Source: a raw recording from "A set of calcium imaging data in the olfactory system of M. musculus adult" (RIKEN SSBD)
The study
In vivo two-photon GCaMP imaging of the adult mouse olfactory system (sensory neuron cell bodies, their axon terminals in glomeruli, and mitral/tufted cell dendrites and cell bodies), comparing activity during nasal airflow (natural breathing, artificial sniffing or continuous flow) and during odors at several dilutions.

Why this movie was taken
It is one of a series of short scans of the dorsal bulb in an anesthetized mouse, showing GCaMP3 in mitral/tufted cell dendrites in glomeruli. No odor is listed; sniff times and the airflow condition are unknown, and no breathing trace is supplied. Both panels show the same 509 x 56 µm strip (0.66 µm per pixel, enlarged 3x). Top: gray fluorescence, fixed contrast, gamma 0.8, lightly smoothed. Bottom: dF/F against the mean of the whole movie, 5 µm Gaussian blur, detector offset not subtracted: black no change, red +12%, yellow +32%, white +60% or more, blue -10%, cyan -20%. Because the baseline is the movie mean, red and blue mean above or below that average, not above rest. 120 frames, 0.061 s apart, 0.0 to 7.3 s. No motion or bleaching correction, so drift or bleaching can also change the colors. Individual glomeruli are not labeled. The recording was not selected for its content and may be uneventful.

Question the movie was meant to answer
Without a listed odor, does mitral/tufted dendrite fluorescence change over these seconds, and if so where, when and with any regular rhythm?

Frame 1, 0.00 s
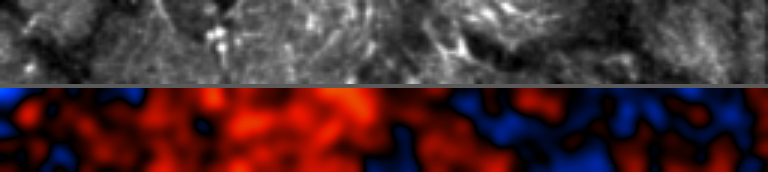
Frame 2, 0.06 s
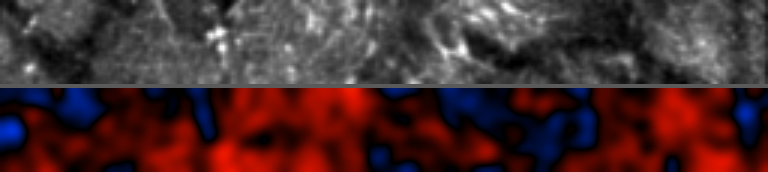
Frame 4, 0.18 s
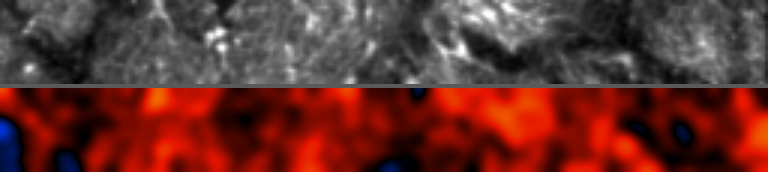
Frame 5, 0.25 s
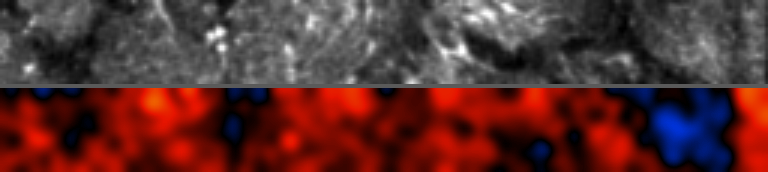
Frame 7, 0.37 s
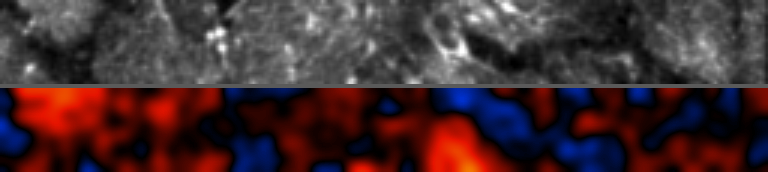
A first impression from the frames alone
The far-end glomerulus leads tissue on both sides, so the phase pattern is an island rather than a gradient. Seen: the far-end glomerulus is already below average at 0.25 s while the far-edge sliver is strongly above. At 2.88 and 3.93 s the glomerulus is bright while both the sliver and the inner neuropil are below average. At 5.83 s the glomerulus has dimmed while both flanks are bright. The notes describe a one-frame lag on the inner side only. Inference: a phase that leads in the middle and lags on both sides fits glomeruli with different input latencies. A tilt, a rigid movement or a one-way travelling wave would give a monotonic phase. Tissue entering at the image edge is the main weakness, because the sliver is narrow.

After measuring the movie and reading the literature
One glomerulus runs ahead of both neighbours
In one recording from an anesthetized mouse with no listed odor, a patch of smell-processing tissue brightens about three times a second, roughly 70 to 90 milliseconds ahead of the tissue on both sides, as expected if separate glomeruli follow the same probable breathing rhythm at different phases.

Four tests this claim needs could not be run: a calcium-insensitive channel, a breathing trace, a wider strip and a repeat on the same field. The cause of the phase difference is therefore untested.

What is seen: one glomerulus, in one movie, runs ahead of tissue on both sides in 20 of 20 cycles. Mitral and tufted cells send tufts of dendrite into glomeruli, each normally fed by one kind of odor receptor, and these can be driven once per breath without odor. Here the far-end glomerulus, the neuropil inward of it and the sliver beyond all oscillate at 2.84 Hz, by 5 to 7.5 percent against 0.25 to 0.41 percent background. The glomerulus peaks about 70 ms before the inner neuropil and 80 ms before the sliver; troughs agree. The reader's frames have the stated contrast, though at 5.83 s the glomerulus is only near its mean. Phase is flat across its core and steps on both sides.

Artefacts: the gray panel gives the same lags. Sideways motion is about 50 nm, and removing shift and defocus terms leaves leads of 73 and 87 degrees. Bright and dim pixels in each region share amplitude and phase. Synthetic one-way waves made no island in 200 tries, while a planted island was recovered. Scan timing advances phase down the image, but row matching keeps 65 and 89 degrees. The movie-mean baseline cannot shift phase and the blur can only shrink a step. Deeper tissue moving in, and blood volume, remain open.

Against: from the middle of the strip to the glomerulus, phase only rises, so the island rests on a sliver about 20 um wide at the image edge. Other edges sometimes carry signal too (this movie's left, movie 07's right). The vertical phase slope differs between regions. The two flanks differ by only 10 to 25 degrees, so they may be one lagging surround.

Repeats: 1 of 3 other movies. Movie 62 has an island leading by 59 and 75 degrees; movie 20 shows a smaller reverse pattern; movie 07 none. Regions were picked after viewing.

Separate glomeruli with separate phases is the best account, about 80 percent. Input latency, inhibition and cell mix are all possible causes, and "leads" is a convention.

The likely source, Iwata and colleagues 2017, could not be opened; citing papers describe sniff-locked calcium signals and airflow responses in most mitral-dendrite glomeruli. The nearest paper opened, PMC7378796, already reports odor-free locking with differing preferred phases in axon-terminal glomeruli and cell bodies. What remains new is only one local map, a clean example of a known phenomenon.

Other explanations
1. Lateral motion, including tissue entering at the edge: about 3%. Shift at 2.84 Hz is about 0.03 px (about 50 nm; it is above its own noise floor, so some motion or its mimic exists). A synthetic 0.05 px shift gives 0.36 % in the sliver and at most 0.18 % in inner regions, only at 0 or 180 deg; 0.25 px gives 1.8 %. Regressing out x/y gradients leaves 73 and 88 deg.
2. Defocus or other z motion, or blood-volume change: about 10%. Adding defocus terms leaves 73 and 87 deg, and a synthetic defocus gives at most 0.24 % at 0 or 180 deg. These terms cannot model new tissue coming in from another depth, nor blood volume, so both stay open.
3. Travelling wave or tilt along the strip: about 2% as sole cause. The inner side alone would fit a gradient; the sliver breaks it, and 0 of 200 one-way synthetic movies made an island.
4. Scan-line timing: phase advances down the image (28-39 deg, all four movies, limit about 62). Row matching keeps the island.
5. Edge, blur or rendering artefact: about 3%. Movies 62 and 20 have almost no signal at the same edge (0.2-0.3 %), though movie 07 has 2.5 % there and this movie's left edge has 2.9 %. The gray panel shows the same step.
6. Sliver and inner tissue being one lagging surround (for example shared neuropil or out-of-focus light) rather than two other glomeruli: not excluded; their lags differ by only about 10-25 deg.
7. Input latency versus local circuit or cell type as the cause: cannot be separated.

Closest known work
Nearest opened: PMC7378796, baseline sniff-locking of axon-terminal glomeruli (215, anesthetized) and of tufted and mitral somata by GCaMP6f, with distributions of preferred phase; mitral phases broad. Same: no odor, units locked to sniffing at differing phases. Differs: axon terminals and cell bodies, with a breathing trace, and no phase map across touching M/T-dendrite glomeruli in the passages read. Left as new relative to it: only the local map of one glomerulus and its flanks.
- Iwata et al. 2017 (no PMC id found, not opened): likely source; whether adjacent phases are mapped is unknown.
- PMC6597857 (opened passages): inhalation-linked latency diversity in mitral and superficial tufted cells, mostly with odor; clean-air responses rare.
- PMC13116878 (opened passages): glomerulus-specific basal activity map partly driven by airflow; steady level, not phase.
- PMC3610170 (opened passages): sniff-locked glomerular M/T imaging in anesthetized mice, with odor.
- PMC8059884 (not opened, abstract start only): variable onset latency of inhalation-linked glutamate input to MT dendrites, a lead for the input-latency mechanism.

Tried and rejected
- Color-decoding artefact: the gray panel reproduces the lags.
- Duplicated frames or saturation: no duplicates; about 0.05% of gray values above 250.
- Rigid shift and defocus: regression and synthetic tests.
- One-way phase ramp plus noise: 0 of 200 islands; planted island recovered.
- Scan-line skew: present in all four movies, removed by row matching.
- One lucky stretch: thirds of the movie and per-cycle lags agree.
- Generic edge effect: absent in movies 62 and 20, but both movie 07's right edge and this movie's left edge carry signal.
- Waveform shape producing a false lag: peaks and troughs both lag; second harmonic is 8-11% of the fundamental.
- Averaging or excerpting: the movie-mean baseline scales brightness but cannot shift phase; the 5 um blur can only mix neighbours and so shrinks a step; the whole recording was used, not selected frames. The crop cuts the sliver, which remains a real weakness.

